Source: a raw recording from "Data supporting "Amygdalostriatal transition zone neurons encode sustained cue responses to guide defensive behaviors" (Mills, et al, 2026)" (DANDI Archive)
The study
The authors image calcium in Drd1a- or Drd2-expressing neurons of the amygdalostriatal transition zone (ASt), between the amygdala and the tail of the striatum, in freely moving mice. It asks how these neurons represent threat and reward cues and how this relates to defensive behaviour.

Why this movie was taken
It is one of many trials in a tone discrimination task (one tone paired with reward, one with shock); this is imaged trial 3 of 31, a reward-tone trial, in male Drd1a-Cre mouse 6868. One-photon head-mounted Miniscope; indicator not named, brighter when a neuron is active. Left: fluorescence, mostly out-of-focus glow. Right: change from each pixel's baseline (30th percentile in this clip), smoothed, with diffuse background and sensor stripes removed; active cells would be bright spots, paired light and dark edges residual motion. Clip 0 to 21.07 s, 159 frames, 2 raw frames averaged each; authors' motion correction, no bleaching correction; scale unknown. Tone starts at 8.7 s (nominally 10 s); mouse in reward port 14.1 to 21.1 s; body speed is low except about 12.6 to 14.8 s. Reward delivery is not logged. The recording was not chosen for its content and may be uneventful.

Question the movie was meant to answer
Does activity of Drd1a-expressing ASt neurons change around the reward-predicting tone or port entry, and if so where, when and for how long?

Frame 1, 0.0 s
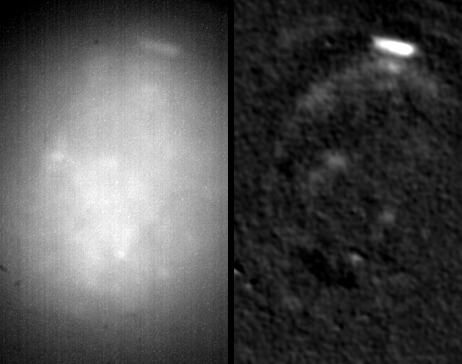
Drd1a-expressing neurons of the ASt are being watched through a head-mounted microscope while a mouse waits, about 8.7 s before the reward tone. Like other striatal D1 cells, they are probably GABAergic projection neurons, usually quiet and driven to fire by converging excitatory input, here likely from auditory cortex, thalamus and amygdala. D1 receptors couple to Gs/Golf, so dopamine can strengthen that drive and help cues acquire value. Spikes open voltage-gated calcium channels and the indicator brightens, then decays over a fraction of a second to seconds, so it outlasts the firing. The trial asks whether the tone or port entry recruits these cells.

Most of the population shows no resolved activity now: the raw glow is pooled, out-of-focus fluorescence from many cells and processes. One compact source near the edge of the field is far above its own baseline, as expected of a neuron already in a calcium transient before any cue. Its stretched shape, lying along the rim, probably reflects off-axis lens distortion rather than cell form. Fainter patches deeper in the field may be weakly active or defocused cells, while the broad arc beneath the rim could be neuropil or residual motion. A decay in place would support a transient.

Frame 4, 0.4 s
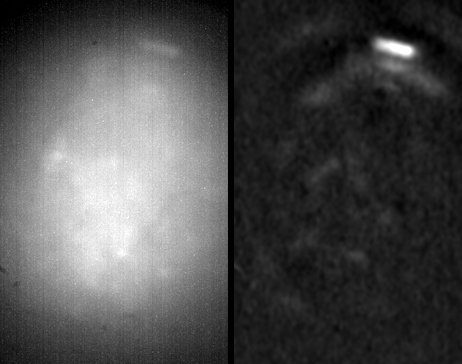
The neuron-like source at the rim stays strongly active through this 0.4 s, while weaker signals deeper in the ASt fall back toward baseline. The rim source holds its place and shape. Its raw glow, which is not clipped, is already falling steadily, by about a sixth relative to the surrounding tissue. Pumps and buffers are therefore probably clearing calcium faster than spikes admit it.

Two of the deeper patches, one central and one between the deep tissue and the rim, fade in place to about half or less, as cells or processes ending brief transients could. A dark patch among them and paired light and dark edges at the border of the field vanish over the same interval, as the tissue settles from a shift of about one pixel. A shift of that size should barely change the two patches, so tissue settling explains the border pairs better than it explains them; a focus change remains possible. The arc beneath the rim source persists and changes its outline, so it remains ambiguous. All this precedes the tone, so it is background rather than a cue response.

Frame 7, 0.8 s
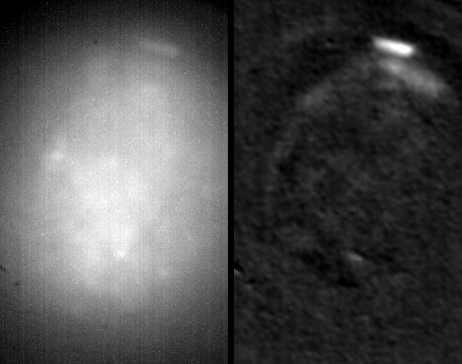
The ASt shifts slightly under the lens during this interval, and only the signal beneath the rim source shows a change that might be neuronal. That patch brightens and spreads along the rim, with the rise already visible at 0.5 s, before clear signs of motion appear at 0.7 s. This order leaves room for a second, defocused cell or local neuropil filling with calcium as inputs drive it. However, a thin arc then extends around the other side of the field, following the lens margin rather than any cell, so a shift in focus or position could explain both.

Deeper in the tissue, a small spot sharpens beside a dark partner just as light and dark pairs return at the field border, so it is probably displaced rather than newly active. The rim source persists, slightly narrower, which fits slow calcium clearance but also a small shift. No deeper Drd1a cell is clearly recruited, and the tone is still about 8 s away.

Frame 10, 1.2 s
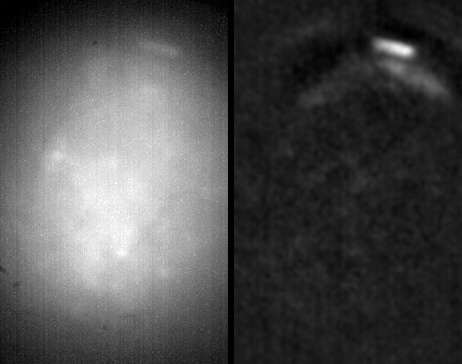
The ASt tissue settles back into place, and no deeper Drd1a cell stays active. The small deep spot, its dark partner and the light and dark pair at the field border fade together and are essentially gone by 1.1 s. A calcium transient could fade this fast with a quick indicator, but it would not erase the dark partner and the border pair at the same time, so this supports displacement.

The rim source stays in place and its raw glow drops by a further tenth, on the same smooth course as before the jolt. A neuron clearing calcium would do this whether or not the tissue moved. The patch beneath it also weakens slightly but outlasts the motion, so brief displacement alone does not explain it. The patch and its fainter counterpart across the field follow the lens margin beside a dark band, which favours a slower change in focus or glow there over one cell's activity; some of the dark band is expected, because subtracting the diffuse background darkens the surround of any bright source.

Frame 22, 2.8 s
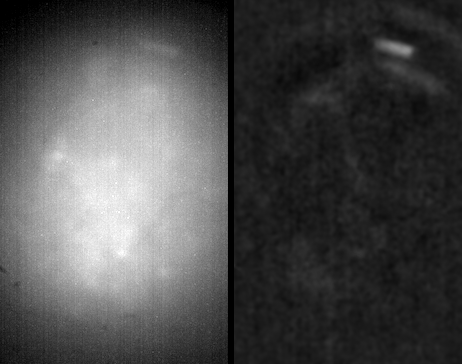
The rim source is now losing signal steadily, to roughly half the display range by 2.8 s, without moving or changing shape. If it is a Drd1a neuron, its firing has fallen and pumps and exchangers are clearing calcium faster than spikes admit it, with the indicator's own unbinding adding to the delay. The raw glow falls on a smooth exponential-like course lasting several seconds, as expected of clearance after strong firing.

The elongated patch beneath it fades too, but faster, with a time constant of about 2 s against 4 to 5 s for the rim source, and the weaker rim patch across the field hardly dims. The three signals therefore do not share one time course, so early bleaching or a single settling of edge glow explains them poorly. The faint arc appearing outside the rim source still suggests some change in focus or glow at the margin. Deeper in the ASt, a broad, very faint haze emerges from about 1.7 s; it could be neuropil or defocused activity, but no individual cell stands out. The tone is still about 6 s away.

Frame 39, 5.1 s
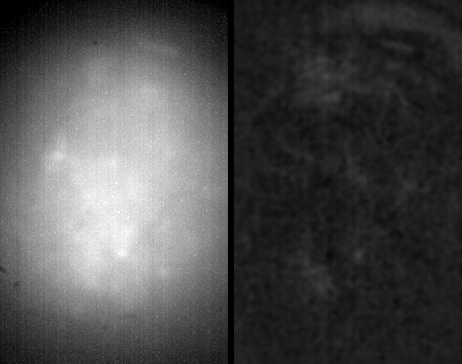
Several brief, separate signals appear in the ASt well before the tone. The strongest is in thin, branching structures at the lateral border, consistent with calcium entering the dendrites or axon of a Drd1a neuron. Absent at 3.6 s, it is strong at 4.0 s, weaker but in place at 4.3 s and nearly gone by 4.7 s. In another Drd1a mouse from this dataset, branches light up beside a firing soma and fade within about a second; here the soma may lie outside the field. The dark bands flanking the branches have no matching dimming in the raw fluorescence, and the tissue holds still, so a shifting vessel or tissue edge is less likely.

A compact central spot then rises from about 4.0 s, peaks near 4.5 s and fades by 5.1 s, in the same place as the central patch at 0.0 s. A weaker spot deeper in the field follows near 4.7 s. Brief spike bursts would fit both.

The rim source continues its smooth decline, nearing baseline by 5.1 s, while the outer arc broadens. The deep haze strengthens until about 3.6 s, then weakens and contracts without resolving a soma; it may be pooled neuropil activity. With the tone about 3.6 s away, any neuronal activity here is spontaneous or related to unlogged behaviour.

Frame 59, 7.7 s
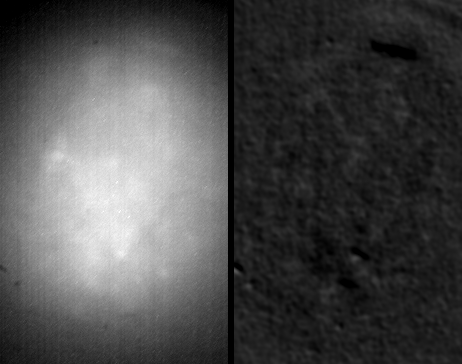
The rim source keeps losing signal along the same smooth course and passes its own baseline at about 6.0 s, so it appears as a dark patch of unchanged shape from 6.4 s. This is the tail of one long decay rather than a new suppression: the raw glow shows no step as it crosses, and by 7.7 s it is still creeping down. The dark patch arises because the baseline is the 30th percentile of the clip, a level this spot exceeds for most of the recording. A Drd1a cell clearing the calcium of an earlier strong burst while staying quiet would look like this; slow change in edge glow is possible but would have to mimic that decay.

Deeper in the ASt, a diffuse patch is brightest at about 5.5 s, then fades; weaker patches follow beside it at 6.8 s and along a thin strand at 7.3 s. Their shifting shapes suggest pooled calcium in neuropil or small vessel changes, with no soma resolved.

By 7.7 s the tissue jolts, giving light and dark pairs at the deep spots and field border, probably from head movement. The tone is still about 1 s away, so none of this is a cue response.

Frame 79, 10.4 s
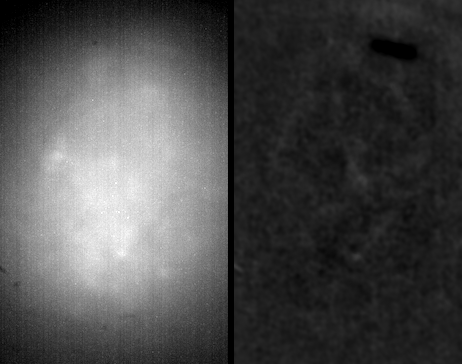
The reward tone begins at 8.7 s, and over its first 1.7 s no Drd1a cell is clearly recruited: no compact source rises and decays at or after onset. The pooled glow, where many unresolved cells contribute, also stays flat to within about 0.3%. A small or sparse response could still be lost, and cells here may respond only on some trials or nearer the reward.

The tissue has largely settled from its jolt by 8.1 s, so motion hides little at tone onset. A diffuse central patch is brightest at 8.1 s, before the tone, then persists as a faint, shifting strand. That timing argues against an auditory response; weak neuropil calcium or a vessel edge is more likely. A small deep spot reappears faintly by 10.4 s, but it lies where light and dark pairs arose during the jolts, so slight displacement could explain it.

The rim source stays below its baseline, with no visible break at the tone; its raw glow flattens onto a floor by about 10 s, completing the long decay. If it is a neuron, it was already quiet before the cue and the tone has not re-excited it.

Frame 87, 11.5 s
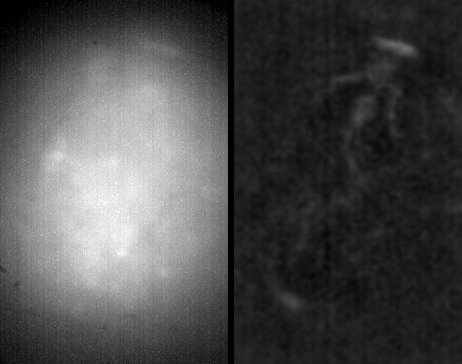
Several parts of the ASt become brighter together about 2.5 s after tone onset, the first good candidate for Drd1a activity during the cue. The rim source breaks sharply from its floor at about 11.2 s; by 11.3 s it is slightly above baseline, and by 11.5 s brighter still. In the same step, a compact patch, thin branches below the rim and a separate spot across the field appear, then strengthen in place. A burst of spikes could admit calcium this fast, and the branches could be dendrites filling with it. In another Drd1a mouse from this dataset, a soma and thin branches beside it light up together in just this way.

This abrupt rise after a slow, smooth decay is the expected shape of a calcium transient and makes edge-glow drift a poor explanation for the rim source. The tissue moves by no more than about a tenth of a pixel, and fixed landmarks stay as sharp as before, so neither a sideways jolt nor a focus shift is evident. The spot across the field is probably another cell sharing the input. The delay suggests anticipation or movement preparation rather than a direct auditory response, though one trial cannot separate these from coincidence. Port entry is still 2.6 s away.

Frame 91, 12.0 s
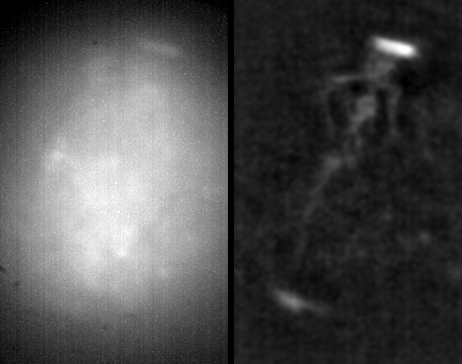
The ASt signal that began rising before movement keeps climbing for another 0.5 s, steadily and without drift. The rim source goes from weak to near the display ceiling, its rise above the floor doubling, and the spot across the field strengthens and lengthens. If the rim source is a Drd1a neuron, continued spiking is admitting calcium faster than it is cleared. Because body speed rises only from about 12.6 s, this precedes locomotion and fits anticipation or preparation.

The patch and branches also strengthen, but the curved strand deeper in the tissue gives way to a straighter one, and together they now reach most of the way across the field. That extent suggests more than one cell. The straight strand rises with the spot across the field, toward which it runs, so it may be that cell's dendrite, while the upper branches probably belong to the rim source. Dark gaps between the branches may be vessels, or partly the darkening that background subtraction leaves beside bright structures. Landmarks keep their place and sharpness, so a focus shift is not evident; blood flow should change more slowly and would not readily light thin lines. The pooled glow also rises by about 1%, so unresolved cells may be joining in.

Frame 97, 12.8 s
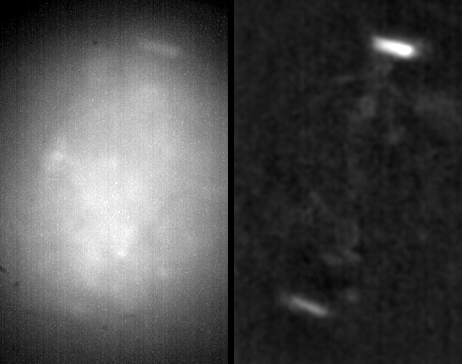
The rim source reaches its peak at about 12.4 s and then starts to decline, just before and as locomotion begins at about 12.6 s. The display ceiling hides this, but its raw rise is down by roughly an eighth at 12.8 s. If the source is a Drd1a neuron, its strongest spiking therefore ended around movement onset. The branches beneath it peak at about 12.1 s and fall by half by 12.8 s. That fits dendrites of the same cell: thin processes clear calcium faster than a soma because of their high surface-to-volume ratio, and in another Drd1a mouse from this dataset branches faded within a second while the soma beside them decayed over several.

Deeper in the tissue, an angular loop appears at 12.1 s, peaks around 12.3 to 12.4 s and is about half as bright by 12.8 s. The spot across the field becomes a bar parallel to the rim source. Its brightest part seems to slide, but two neighbouring fixed sources account for this: the first peaks near 12.0 s, with the straight strand, and the second near 12.4 s, with the loop. Two adjacent cells firing in turn, each with its own dendrites, is the simplest reading, although a capillary loop or refracted light remains possible for the loop.

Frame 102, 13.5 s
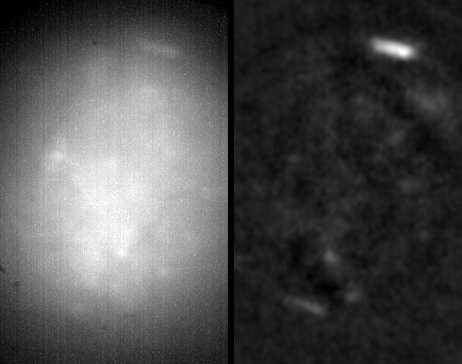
The deep spot brightens abruptly while the mouse is moving, about half a second before port entry. It is faint at 13.1 s, clear at 13.3 s and strong by 13.5 s, as the pooled glow across the tissue rises by about 1.4%. The measured tissue shift predicts almost no change there, and this spot lies apart from the deep landmark that gave light and dark pairs in earlier jolts, so a Drd1a soma firing a brief burst is plausible. Its dark surround is mostly relative, because the raw fluorescence there does not clearly fall. Local deformation during movement cannot be excluded.

The rim source keeps dimming in place, having lost about a third of its peak rise by 13.5 s. If it is a Drd1a neuron, calcium is being cleared after firing that was strongest around movement onset rather than at the port. The parallel bar fades too, faster than the rim source, as separate cells decaying at their own rates would.

The remaining thin branches are lost by about 13.1 s, though a small spot at the deep end of one of them stays faintly visible to 13.5 s. Near the lateral border, a broad, soft patch strengthens from 12.9 to 13.3 s beside a darkening strip, more like tissue or vessels shifting as the mouse moves than a resolved cell.

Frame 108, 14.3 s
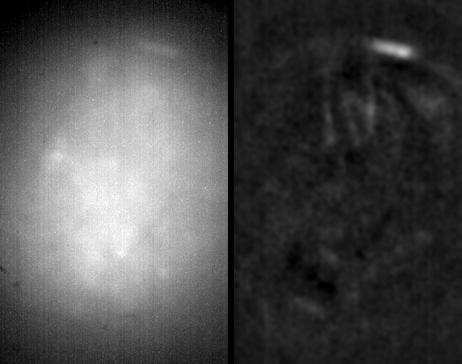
The rim source keeps losing signal straight through port entry at 14.1 s, with no pause or rebound. If it is a Drd1a neuron, calcium clearance outpaces entry from spiking, so reaching the port has not visibly re-excited it. The parallel bar across the field also fades, on its own faster course.

Around port entry, several thin, roughly parallel strands emerge in the tissue below the rim: barely visible at 14.0 s, distinct at 14.1 s and sharper by 14.3 s. Input around port arrival could admit calcium into dendrites or axons this quickly, and their cell body may lie out of focus or outside the field, since no soma brightens with them. Although the mouse is still moving, the tissue shifts by no more than about a tenth of a pixel and fixed landmarks keep their sharpness, so a focus change that merely reveals texture is not evident. Vessels or unlabelled fibre bundles could still make the dark gaps between them.

The deep spot peaks near 13.6 s and drops by more than half by 14.0 s, completing a brief transient that began before the port was reached. The soft lateral patch persists with little net change.

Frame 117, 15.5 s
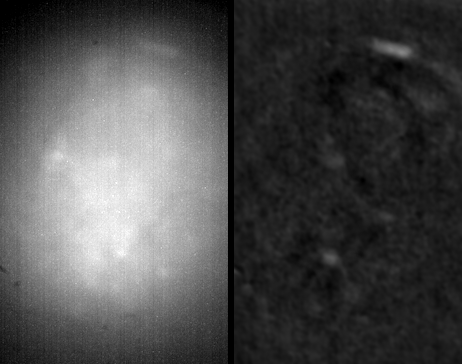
Two compact spots brighten in the ASt about 1 s after port entry, good candidates for activity of Drd1a cells at the port. A central spot emerges at 14.9 s, peaks near 15.2 s and starts to fade; the deep spot returns at 15.1 s and is still rising at 15.5 s, when a third spot between it and the rim is just appearing. All stay in place after movement slows at about 14.8 s, so brief bursts admitting calcium into somata are possible. The measured tissue shift predicts only about a tenth or less of their signal, so resettling explains them poorly. Neither early spot is specific to the port, however: the central one brightened near 4.5 s, before any cue, and the deep one before port entry.

The strands below the rim rise and fade within about a second, lost by 14.9 s. That is a reasonable duration for dendritic calcium, but the end of movement falls at the same time, so a mechanical contribution cannot be excluded. The rim source dims smoothly to about two fifths of the display range, with no rebound in the port. The parallel bar fades to a trace by about 15 s while the rim source persists, so the two do not share one time course.

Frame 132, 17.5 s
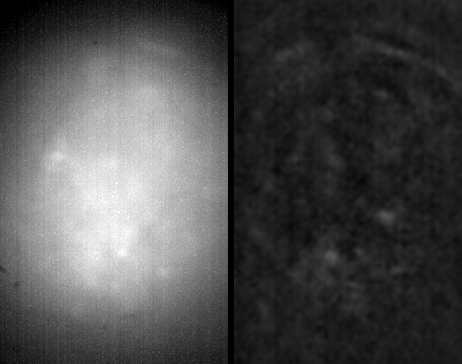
Two, possibly three, small groups of Drd1a neurons or single cells appear to fire about 1.5 to 2.5 s after port entry, the strongest compact activity so far. The deep spot peaks near 16.0 s, about 3% above its local fluorescence, falls to roughly a third of that by 17.1 s and partly returns by 17.5 s. A second compact spot, between it and the rim, is faint at 15.5 s, strong at 16.1 to 16.5 s, down by about half at 17.1 s and partly back by 17.5 s. A third beside it rises and peaks with the deep spot but is gone by 17.1 s.

They stay in place without strong dark partners while the mouse is nearly still, and tissue displacement predicts almost none of their signal, as expected of spike bursts followed by calcium clearance. The common onset, when the pooled glow also steps up by about 1.4%, suggests shared input; their different durations argue against one field-wide brightness change. Reward consumption could drive them, but its timing is unlogged.

The central spot is lost by about 16 s. The rim source continues its slow decay and shrinks to part of a thin arc along the lens margin, as an off-axis cell fading into edge glow might.

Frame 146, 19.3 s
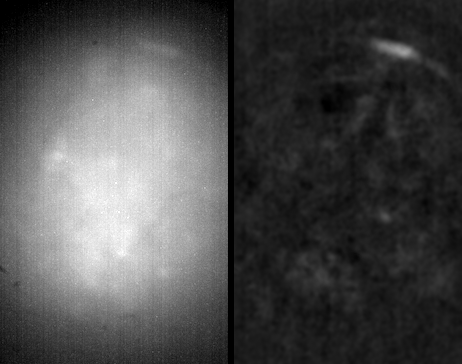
The rim source abruptly regains signal while the mouse sits nearly still in the port: it sinks to a dark notch by 18.7 s, is near baseline at 19.1 s, and is clearly bright in place by 19.3 s. A fresh spike burst could admit calcium this fast. Diverging branches appear below it at the same moment, in the same places as at 11.3 to 12.0 s. A source that fires again with the same branches, after another slow decay, is what one Drd1a neuron and its dendrites would show. Landmarks and tissue position stay stable, so a focus shift is not evident. Because this rise has neither tone onset nor locomotion, the cell is not tied to anticipation alone; licking or reward could drive it, but both are unlogged.

A separate set of thin strands comes and goes between about 17.6 and 18.4 s, in the same places as the strands at port entry and again with no soma. This repeat favours fixed processes or vessels over a random displacement.

The spot between the deep spot and the rim weakens by about 18.4 s and returns by 19.1 s, consistent with intermittent firing. The deep spot stays compact to about 18.0 s, then dissolves into diffuse haze, and a second hazy patch peaks near 18.7 s, possibly pooled neuropil activity.

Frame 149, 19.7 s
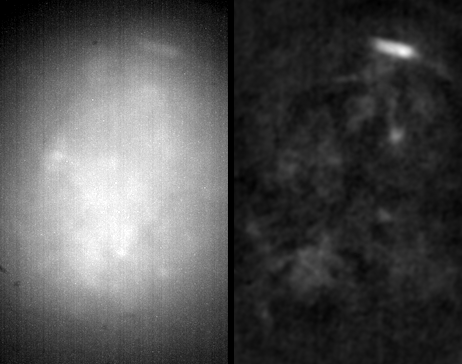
Activity spreads across the ASt about 5.5 s after port entry. The pooled glow jumps by about 3% within 0.2 s at 19.6 to 19.7 s, more in the tissue nearer the rim source than far from it. The rim source has already climbed to its second peak, near the display ceiling, so it leads this rise. Many unresolved Drd1a cells and their processes responding to shared input could brighten the tissue this fast; dilating vessels usually act more slowly and tend to dim it. The tissue holds still, so motion is unlikely, but a calcium-independent cause cannot be ruled out without a control signal.

A possible Drd1a soma brightens at the deep end of one of the two branches below the rim. The branch is sharp by 19.5 s; its tip then swells into a compact spot by 19.7 s as the stalk softens. Because the branch appeared with the rim source, the spot may be a second cell lying over it rather than the branch's own soma. The apparent spread is too slow for a spike travelling along the process.

The deep haze strengthens from 19.6 s, fitting pooled neuropil activity, as the dark patch beside the branches fills in. The earlier candidate between the deep spot and the rim holds at a moderate level.

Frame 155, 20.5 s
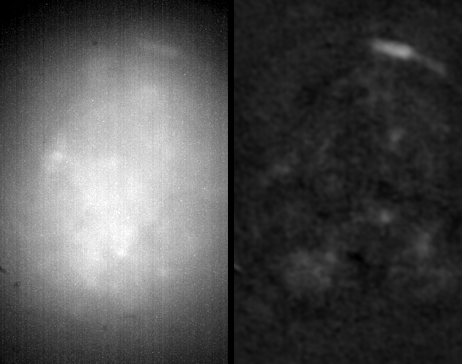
The field-wide rise peaks at about 19.9 s and ebbs: the pooled glow, up by about 4% since 19.5 s, loses more than half of that gain by 20.5 s. A brief surge of shared activity in Drd1a cells and neuropil would fit, though a calcium-independent brightening cannot be excluded.

The candidate soma at the branch tip completes most of a brief transient: it peaks near 19.9 s and falls to about two fifths by 20.5 s. Calcium clearance after a short burst would fit, and its smooth decay outlasts its branch. Fine loops and strands around it are clearest at 19.9 to 20.0 s and mostly gone by 20.3 s, rising and falling with the pooled glow; they may be thin processes sharing the surge, although vessels remain possible. The central spot also reappears weakly at 19.7 to 19.9 s.

The candidate between the deep spot and the rim strengthens by 20.1 s and persists as its neighbour fades, so they do not simply rise and fall together. This supports intermittent firing. A softer patch beside it peaks near 20.3 to 20.4 s.

The rim source decays after its second peak, as clearance would produce, while a tail of glow extends along the lens margin. By 20.5 s a border mark and a dark patch beside the fading deep haze suggest slight displacement.

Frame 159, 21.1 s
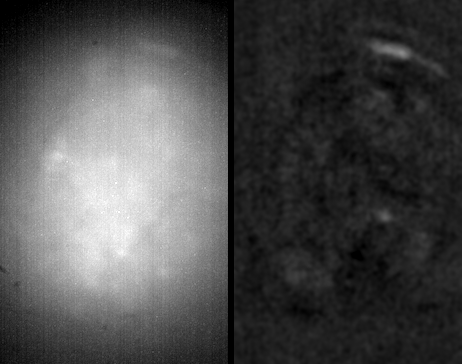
The ASt ends the trial with one compact Drd1a candidate still active: the spot between the deep spot and the rim holds its place and stays bright to 21.1 s, while most of its surroundings fade. Continued or repeated spiking could keep its calcium topped up. The branch-tip candidate loses its compact form by about 20.8 s, completing its transient, and the soft patch beside the persistent spot, the deep haze and the pooled glow also weaken. This separation makes a field-wide brightness change a poor explanation for the persistent spot, although a darkening patch nearby leaves local displacement possible.

The rim source dims further in place, with its tail along the lens margin. Its rapid rises and slow decays, in place and twice with the same branches, make an off-axis Drd1a neuron more likely than edge optics alone.

Across the trial, no resolved cell responds at tone onset. About 2.5 s into the tone and before movement, the rim source and cells across the field rise together, probably as calcium transients with dendrites. Later activity is sparse and intermittent, with a brief field-wide surge near 19.9 s; one trial cannot tie either to cue, movement or reward.

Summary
Drd1a-expressing ASt neurons probably integrate auditory, thalamic and amygdala input, with dopamine acting through D1 receptors to adjust that drive. Spiking admits calcium and brightens the indicator; clearance then dims it. Most cells here stayed unresolved in pooled fluorescence. A bright rim source, probably a neuron stretched by off-axis lens distortion, decayed smoothly from 0 s to its floor near 10 s. Brief spontaneous signals appeared at 4.0 to 4.7 s in lateral branches and a central spot. No compact cell responded when the tone began at 8.7 s, and pooled glow stayed flat. From 11.2 s the rim source, thin branches and two neighbouring sources across the field rose before movement; the rim source peaked near 12.4 s and decayed through port entry at 14.1 s. In the port, the central, deep and in-between spots brightened at 15.2 to 16.5 s. The rim source and its branches rose again at 19.2 s, followed by a branch-tip spot and a field-wide rise of about 4%, both peaking near 19.9 s. The in-between spot remained visible at 21.1 s.

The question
Partly. I saw no change at tone onset (8.7 to 11.1 s), in compact cells or in the pooled glow, although weak responses could be hidden. The best candidate for cue-period activity is the rise from 11.2 to 12.4 s, about 2.5 s into the tone and before body speed increased: fast rise, slow decay, branches that fade first, and no measured shift or loss of focus. It lasted about 1 to 2 s in the branches and several seconds in the rim source. At the port, the deep spot was strongest (16.0 s) and the in-between spot most persistent (15.5 to 21.1 s, waxing and waning). These are not specific to the port: the central spot also brightened near 4.5 s, the deep spot at 13.6 s, before entry, and a patch lay at the in-between place at 0.0 s. One trial without reward timing cannot tie any of this to cue, movement or reward.

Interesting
1. The rim source rises at 11.2 and 19.2 s, each time with branches in the same places that fade before it does. Known somata in another Drd1a mouse of this dataset show the same pattern, and a second mouse has similar stretched sources at its lens edge. One neuron with its dendrites is the simplest reading. Fairly high confidence. Extract its trace across all 31 trials, aligned to tone, movement, port entry and licking.

2. The pooled glow rises by about 4% between 19.5 and 19.9 s, unevenly across the tissue. It may be a brief population surge, perhaps during reward consumption, but illumination or blood volume could contribute. Low to moderate confidence. Record a calcium-independent channel and log licks.

3. Parallel strands appear in the same places at 14.1 to 14.4 s and 17.7 to 18.0 s with no bright soma. They could be dendrites of a cell outside the field, or vessels. Low confidence in either. Compare with a labelled vessel map and small focus steps.

